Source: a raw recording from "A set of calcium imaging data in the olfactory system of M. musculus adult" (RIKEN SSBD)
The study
Two-photon GCaMP imaging in living adult mice of sensory neuron cell bodies, their axon terminals in glomeruli, and mitral/tufted cells. The collection compares activity during nasal airflow (natural breathing, artificial sniffing or continuous flow) and during odors at several dilutions.

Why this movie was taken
It is one of many odor recordings, here butyric acid 1:100 (inferred from the file label) for 12 s in a tracheotomized mouse, with artificial sniffing at one cycle per 0.6 s (inferred). GCaMP3 reports calcium in mitral/tufted cells, probably dendrites in glomeruli (inferred). Both panels show the same 505 x 24 µm strip, 0.66 µm per pixel. Top: gray fluorescence, lightly smoothed. Bottom: dF/F against the mean of 48-53 s, blurred by 4 µm: black no change, red +30%, yellow +80%, white +150% or more, blue -25%, cyan -50%. The 253 frames, 0.111 s apart, each average 3 scans and cover 48.0-75.9 s of an 81 s recording. Odor onset was not recorded; about 55 s is inferred from other trials, which would put the end near 67 s. No motion or bleaching correction; no breathing trace.

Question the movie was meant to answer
Does calcium signal in the strip change around the odor period, and if so where, when and in which direction, and does it follow the sniff cycle?

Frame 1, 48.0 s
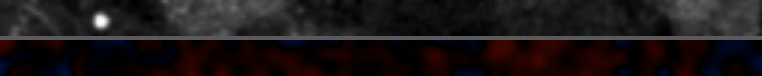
Mitral and tufted cells, the output neurons of the olfactory bulb, are at rest here, being driven only by artificial sniffs. Each usually sends one apical dendrite into a single glomerulus, where axons of sensory neurons sharing one odorant receptor release glutamate onto it. Periglomerular and short-axon cells inhibit that exchange, and granule cells inhibit the lateral dendrites deeper down, so an odor can raise or lower output. GCaMP3 reports the resulting calcium, but it is slow and blurs individual spikes. In other work, airflow alone can pace these cells, partly because sensory neurons respond to mechanical pressure.

Two paler, finely textured patches, one roughly 95 µm across and another at the far end, are probably dendritic tufts in separate glomeruli, with dimmer tissue between them. Thin curved processes look like dendrites; the compact, roughly 10 µm bright body beside them could be a soma, and its steady brightness need not mean activity.

Calcium is near baseline: weak, patchy rises spread across the middle of the strip and slight dips lie near the ends. These could be one phase of the sniff cycle or noise, which a single frame cannot separate. Butyric acid will test whether particular glomeruli are excited, suppressed or paced by sniffing.

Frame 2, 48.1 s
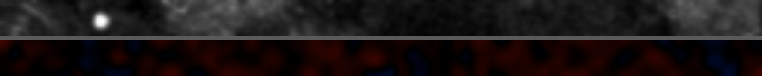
The mitral and tufted cells stay at rest, with no calcium event that stands out from frame-to-frame flicker. Over 0.11 s, less than a fifth of an artificial sniff, the small rises and dips rearrange without following either presumed glomerular tuft. In the dim tissue between the tufts, one weak rise is replaced by almost no change. That fits photon noise, which dF/F exaggerates where baseline fluorescence is low. Speed alone does not exclude calcium, because GCaMP3 can release half its calcium in about 0.13 s at body temperature [PMC4630588].

A faint positive bias of a few percent persists across much of the strip, but not in the far tuft. It could be a response to airflow shared by some glomeruli, or slight bleaching, since these frames come at the start of the period used as baseline; bleaching should not spare one tuft. Several sniff cycles are needed to tell: pacing should repeat every 0.6 s, whereas bleaching should only decline. The presumed soma is also steady, giving no sign of a burst.

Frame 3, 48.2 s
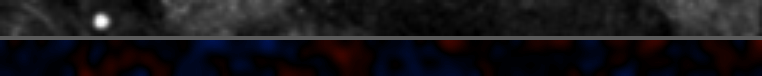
The mitral and tufted cells remain near rest, but the faint positive bias has gone within 0.11 s, and not evenly. The larger presumed tuft slips from about +1% to -2% and the dim tissue bordering the far tuft falls from about +3% to baseline, while the far tuft and the presumed soma hold. Bleaching, suggested earlier, would fade gradually, and a fluctuation in laser power would move every part of the strip, so both become less likely. The falling phase of a weak sniff-driven signal fits better, since GCaMP3 can lose a few percent this quickly. One drop still cannot show a 0.6 s rhythm.

The larger tuft's dip covers only part of its width, and similar dips appear in the dim tissue beside it, so nothing yet suggests inhibition of one glomerulus. The presumed soma shifts by only about 0.2 µm, within its frame-to-frame jitter. Fluctuations of this size set the level an odor response must exceed.

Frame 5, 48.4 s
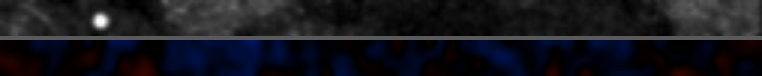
The larger presumed tuft now stays about 4% below baseline, the first change here to hold its place. Its dip was partial at 48.2 s, spread over most of its width by 48.3 s and remains at 48.4 s. The dim tissue bordering the far tuft dips too, by about 4% at 48.3 s and 2% now, whereas the middle of the dim stretch and the far tuft stay near baseline. Photon noise averaged over areas this size amounts to only about 1% and should not favour the same two places in successive frames.

One possibility is a trough between sniffs: glutamate release from sensory axons pauses and GCaMP3 dims as dendrites clear calcium. If so, both places should brighten again within a few tenths of a second and repeat every 0.6 s. A slight focus shift could also dim them, but it would have to spare the tissue between. Any pacing is not evidently shared by the far tuft. The presumed soma is steady, and odor is not expected yet.

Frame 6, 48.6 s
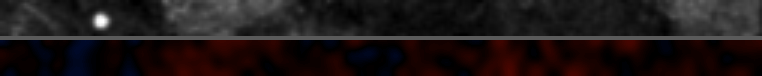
The larger presumed tuft has gone from about 4% below baseline to 4% above it in 0.11 s, the rebound expected if sniff-driven glutamate release had resumed. GCaMP3 rises faster than it falls, so a small calcium influx could begin this quickly. The weak positive bias of 48.0-48.1 s has also returned about 0.6 s later, near one artificial sniff cycle, although a single return does not establish a rhythm.

The rise is not confined to that tuft: the dim tissue bordering the far tuft, which dipped with it, recovers to about +3%. The middle of the dim stretch and the far tuft rise by only 1-2%. Mitral/tufted dendrites in these two places might therefore share airflow drive that others receive more weakly. The presumed soma is back within about 0.1 µm of its resting position after a shift of roughly 0.3 µm, no larger than its usual jitter. Tissue movement with pulse or ventilation could contribute, but would not readily lift two places and largely spare the tissue between them. The soma's brightness shows no burst.

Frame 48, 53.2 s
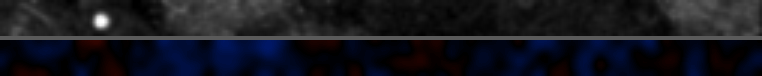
The artificial sniffs are pacing at least two glomerulus-sized patches, although mean calcium stays at its resting level. The larger presumed tuft rises eight times between 48.7 and 52.9 s, once every 0.60 s, swinging about 5% either side of baseline. In the latest cycle it is below baseline at 52.6 s, peaks near +7% at 52.9 s and falls to the shallow dip seen now.

The dim tissue bordering the far tuft keeps the same rhythm, swinging 3-4% and peaking about 0.05 s earlier, so it is probably a second, fainter glomerulus. Between them, a wide dim stretch barely changes, and the far tuft and presumed soma move by about 1% or less. This makes the pacing spatially specific: airflow-driven glutamate release is probably stronger in some glomeruli than in others. A small movement linked to the sniff may contribute, but it should not pick out two patches and spare the tissue between. With odor not expected until about 55 s, any response must exceed this swing.

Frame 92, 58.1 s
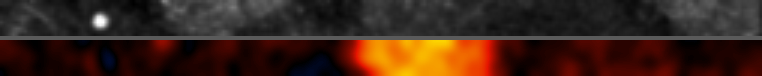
Butyric acid reached the glomeruli at about 55.6 s, and one is responding strongly. Its mitral/tufted dendrites fill a sharply bounded patch 80-90 µm wide, in the dim stretch that was neither bright nor clearly paced at rest. The first pulse reaches only about +32% at 55.9 s and half subsides; the next, at 56.4 s, reaches +64%. Calcium then peaks near +71% at 57.6 s, falls to about +36% by 58.0 s and is already back to +57%. Each sniff probably renews glutamate release from odor-activated sensory axons before calcium and GCaMP3 have recovered, which keeps the troughs high. The growth from first to second sniff could be odor building up or facilitation of the input, as glutamate imaging has shown for some glomeruli [PMC8059884].

The larger tuft responds from the first sniff at nearly full size, +25-29% at each of four peaks from 56.0 to 57.7 s, against +7% before odor, then returns nearly to baseline. It now peaks about 0.15 s after the strong responder, and its lag behind the paced glomerulus near the far tuft has grown from about 0.05 to 0.15 s, so odor delays its output. Weaker drive or local inhibition could do this. That neighbour and the far tuft gain only a few percent. The sharp border, differing timing and steady presumed soma argue against movement.

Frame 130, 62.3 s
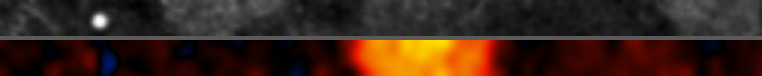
The butyric acid response is being sustained and paced rather than fading in the most active glomerulus. Its mitral/tufted dendrites swing from about +70% at 61.8 s to just below +40% at 62.1-62.2 s, then jump back to nearly +60% now. The peak and trough match those near 57.6 and 58.0 s in size and fall 4.2 s later, exactly seven 0.6 s sniffs, which makes sniff locking much firmer. The steep rise suggests a brief burst of glutamate release; the slower fall probably combines calcium clearance with GCaMP3 decay. Little net adaptation is visible here, so sensory input and local inhibition may be near balance.

The larger tuft behaves differently. Its peaks shrink from +19% at 58.3 s to +9% at 59.5 s, then partly recover to +15-18% by 60.2-62.0 s, always about 0.15 s late. That is adaptation particular to this glomerulus, through its sensory input or local inhibition. The glomerulus next to the responder, toward the far tuft, still swings with each sniff from about -1% to +8%, so its brief dips are troughs rather than lateral inhibition. The curved processes beyond the presumed soma rise by up to 9% about half a cycle after the responder, another sniff phase. The far tuft remains about 3% above baseline.

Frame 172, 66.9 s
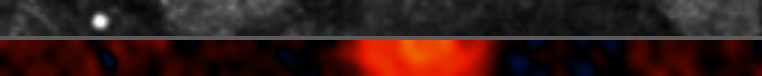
Sniff-driven excitation of the active glomerulus is slightly weaker late in the butyric acid period. Its mitral/tufted dendrites peak near +64% at 66.6 s, against about +69% at 61.8 s, and the trough is down from about +39% to +35%. The new peak comes 4.8 s after that one, exactly eight sniffs, so the drive has shrunk a little while the timing held. The larger tuft loses proportionally more: its peaks, still about 0.15 s late, drop from +17% at 62.0 s to +8-9% at 66.2-66.8 s.

Receptor adaptation, depleted glutamate release or growing inhibition of the sensory axon terminals could each produce this, to different degrees in each glomerulus. The other glomeruli have not sunk below their resting mean, which argues against bleaching as the main cause.

Opposite changes flanking the presumed soma mark a real tissue shift of about 0.6 µm since before odor, which might also trim the peaks. The rise of about 9% at the far tuft's near border is different: it pulses with the sniffs, so it is probably a weak response rather than drift. Odor offset is not yet evident: 66.9 s resembles an ordinary trough.

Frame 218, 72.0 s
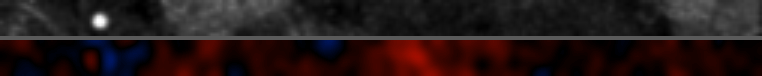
Butyric acid drive ended just after 67.2 s, and several groups of mitral/tufted dendrites reacted to its removal. The active glomerulus gives one last full pulse, about +62% at 67.2 s; no renewed rise follows, and it falls to half by 67.5 s and to +15% by 68.0 s, about as calcium clearance and GCaMP3 would allow. A residue near +10-15% then fades slowly, most persistent along a fixed streak.

As that glomerulus collapses, the curved processes beyond the presumed soma brighten to about +13% at 67.8 s, fade by half within a second and are near rest by 70 s. This looks like an off response, probably excitation after release from inhibition; some mitral/tufted cells elsewhere respond to falling odor concentration [PMC6397952]. The larger tuft's pulses also strengthen, to +11-14% at 67.9-69.2 s, before sinking to about -8% at a trough at 71.8 s and regaining baseline now.

The glomerulus beyond the responder instead stays 3-6% below rest over most of 67.6-68.8 s, a brief suppression, then resumes pacing around baseline, with a dip at 71.7 s and a peak at 71.9 s. Inhibition or reduced sensory input could cause it. The presumed soma hardly shifts across odor offset, so sideways drift does not explain these opposite changes.

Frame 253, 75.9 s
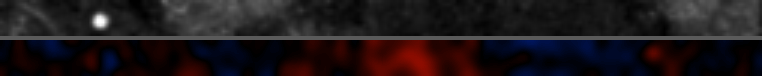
Artificial sniffing still paces the mitral/tufted dendrites, while the odor-activated glomerulus has nearly lost its rhythm. The larger tuft dips to about -5% at 75.3-75.5 s, rises to about +6% at 75.7-75.8 s and falls back by 75.9 s, the same size of swing as before odor. Its rhythm is therefore probably driven mainly by airflow. The glomerulus beyond the active one peaks earlier, at 75.6 s, and dips again now, seven sniffs after its 71.7 s trough. The larger tuft trails it by about 0.12 s, against 0.05 s before odor, so the delay added by odor has not fully reversed. Different airflow sensitivity of their sensory axons, or local inhibition, could set these phases; uniform movement would not.

The active glomerulus is still about 8% above rest, highest along the same streak, with sniff-linked fluctuations of only about 1%. The residue is fading, from roughly +10% at 72.0 s. Lingering odor should have kept stronger sniff pulses, so slow clearance of calcium or persistent network activity is more likely. The presumed soma is easing back toward its original place, but its half-micron sideways shift is too small to brighten this smooth patch so much. A change in focal depth remains possible.

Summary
Each glomerulus collects sensory axons sharing one receptor; their glutamate drives mitral/tufted dendrites, while local inhibition shapes the output. Before odor, artificial sniffing already paced two patches every 0.60 s: the larger tuft by about 5% either side of rest, and a fainter glomerulus near the far tuft by 3-4%. The future responder between them was nearly still.

Butyric acid took effect at about 55.6 s. The responder's first pulse reached about +32%, the next +64%; later peaks were +62-71% and troughs about +35-40%, because each sniff renewed input before calcium and GCaMP3 had recovered. It lost only about a tenth of its peak by the end. The larger tuft responded at nearly full size on the first sniff, +25-29%, then adapted to +8-18%.

After a last full pulse at 67.2 s the response collapsed to +15% by 68.0 s, so excitation lasted about 12 s, matching the stated odor duration. The curved processes beyond the presumed soma then brightened briefly to about +13%, and the glomerulus beyond the responder sank 3-6% below rest for just over a second. The responder's residue faded slowly to about +8% at 75.9 s, while its neighbours stayed weakly paced, probably by airflow.

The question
Yes. Mitral/tufted calcium rises strongly in one sharply bounded patch 80-90 µm wide, from about 55.6 to 67.5 s, and more weakly in the larger tuft and several other places. Both the weak pacing without odor and the strong pulses with it repeat every 0.60 s, matching the stated artificial sniff. Without a breathing trace, their phase within the sniff is unknown.

Relative phases differ. During odor the larger tuft peaks about 0.15 s after the responder, and the curved processes about half a cycle after it. No glomerulus is held below rest during odor; the one clear sustained decrease, in the glomerulus beyond the responder, follows odor offset. The far tuft gains only about 3%. Three other trials of the same field repeat the strong response, the pacing and the phases.

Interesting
1. The responder doubles its pulse from first to second sniff in all four trials, while the larger tuft is already near full size. This argues against odor build-up alone and suggests facilitation particular to a glomerulus, as seen in glutamate imaging [PMC8059884]; a less sensitive receptor could also explain it. I am confident of the step, not its cause. Measuring odor concentration while imaging sensory terminals at several dilutions would help.

2. Odor retimes the larger tuft. It trails the glomerulus beyond the responder by about 0.05 s before odor, 0.15 s during it and 0.12 s afterwards, with similar shifts in the other trials. I am confident of the shift; changed sensory drive or inhibition could cause it. Recording airflow, imaging sensory terminals and blocking local inhibition would separate these.

3. Odor removal evokes opposite changes: a brief off response in the processes in all four trials, and an undershoot beyond the responder in three. Release from inhibition is my guess for the first, since some mitral/tufted cells respond to falling concentration [PMC6397952]. The tissue also shifts sideways by about 0.65 µm during odor, but not noticeably across offset. A calcium-insensitive reference label and a no-odor control would exclude focus changes, also for the slow residue.

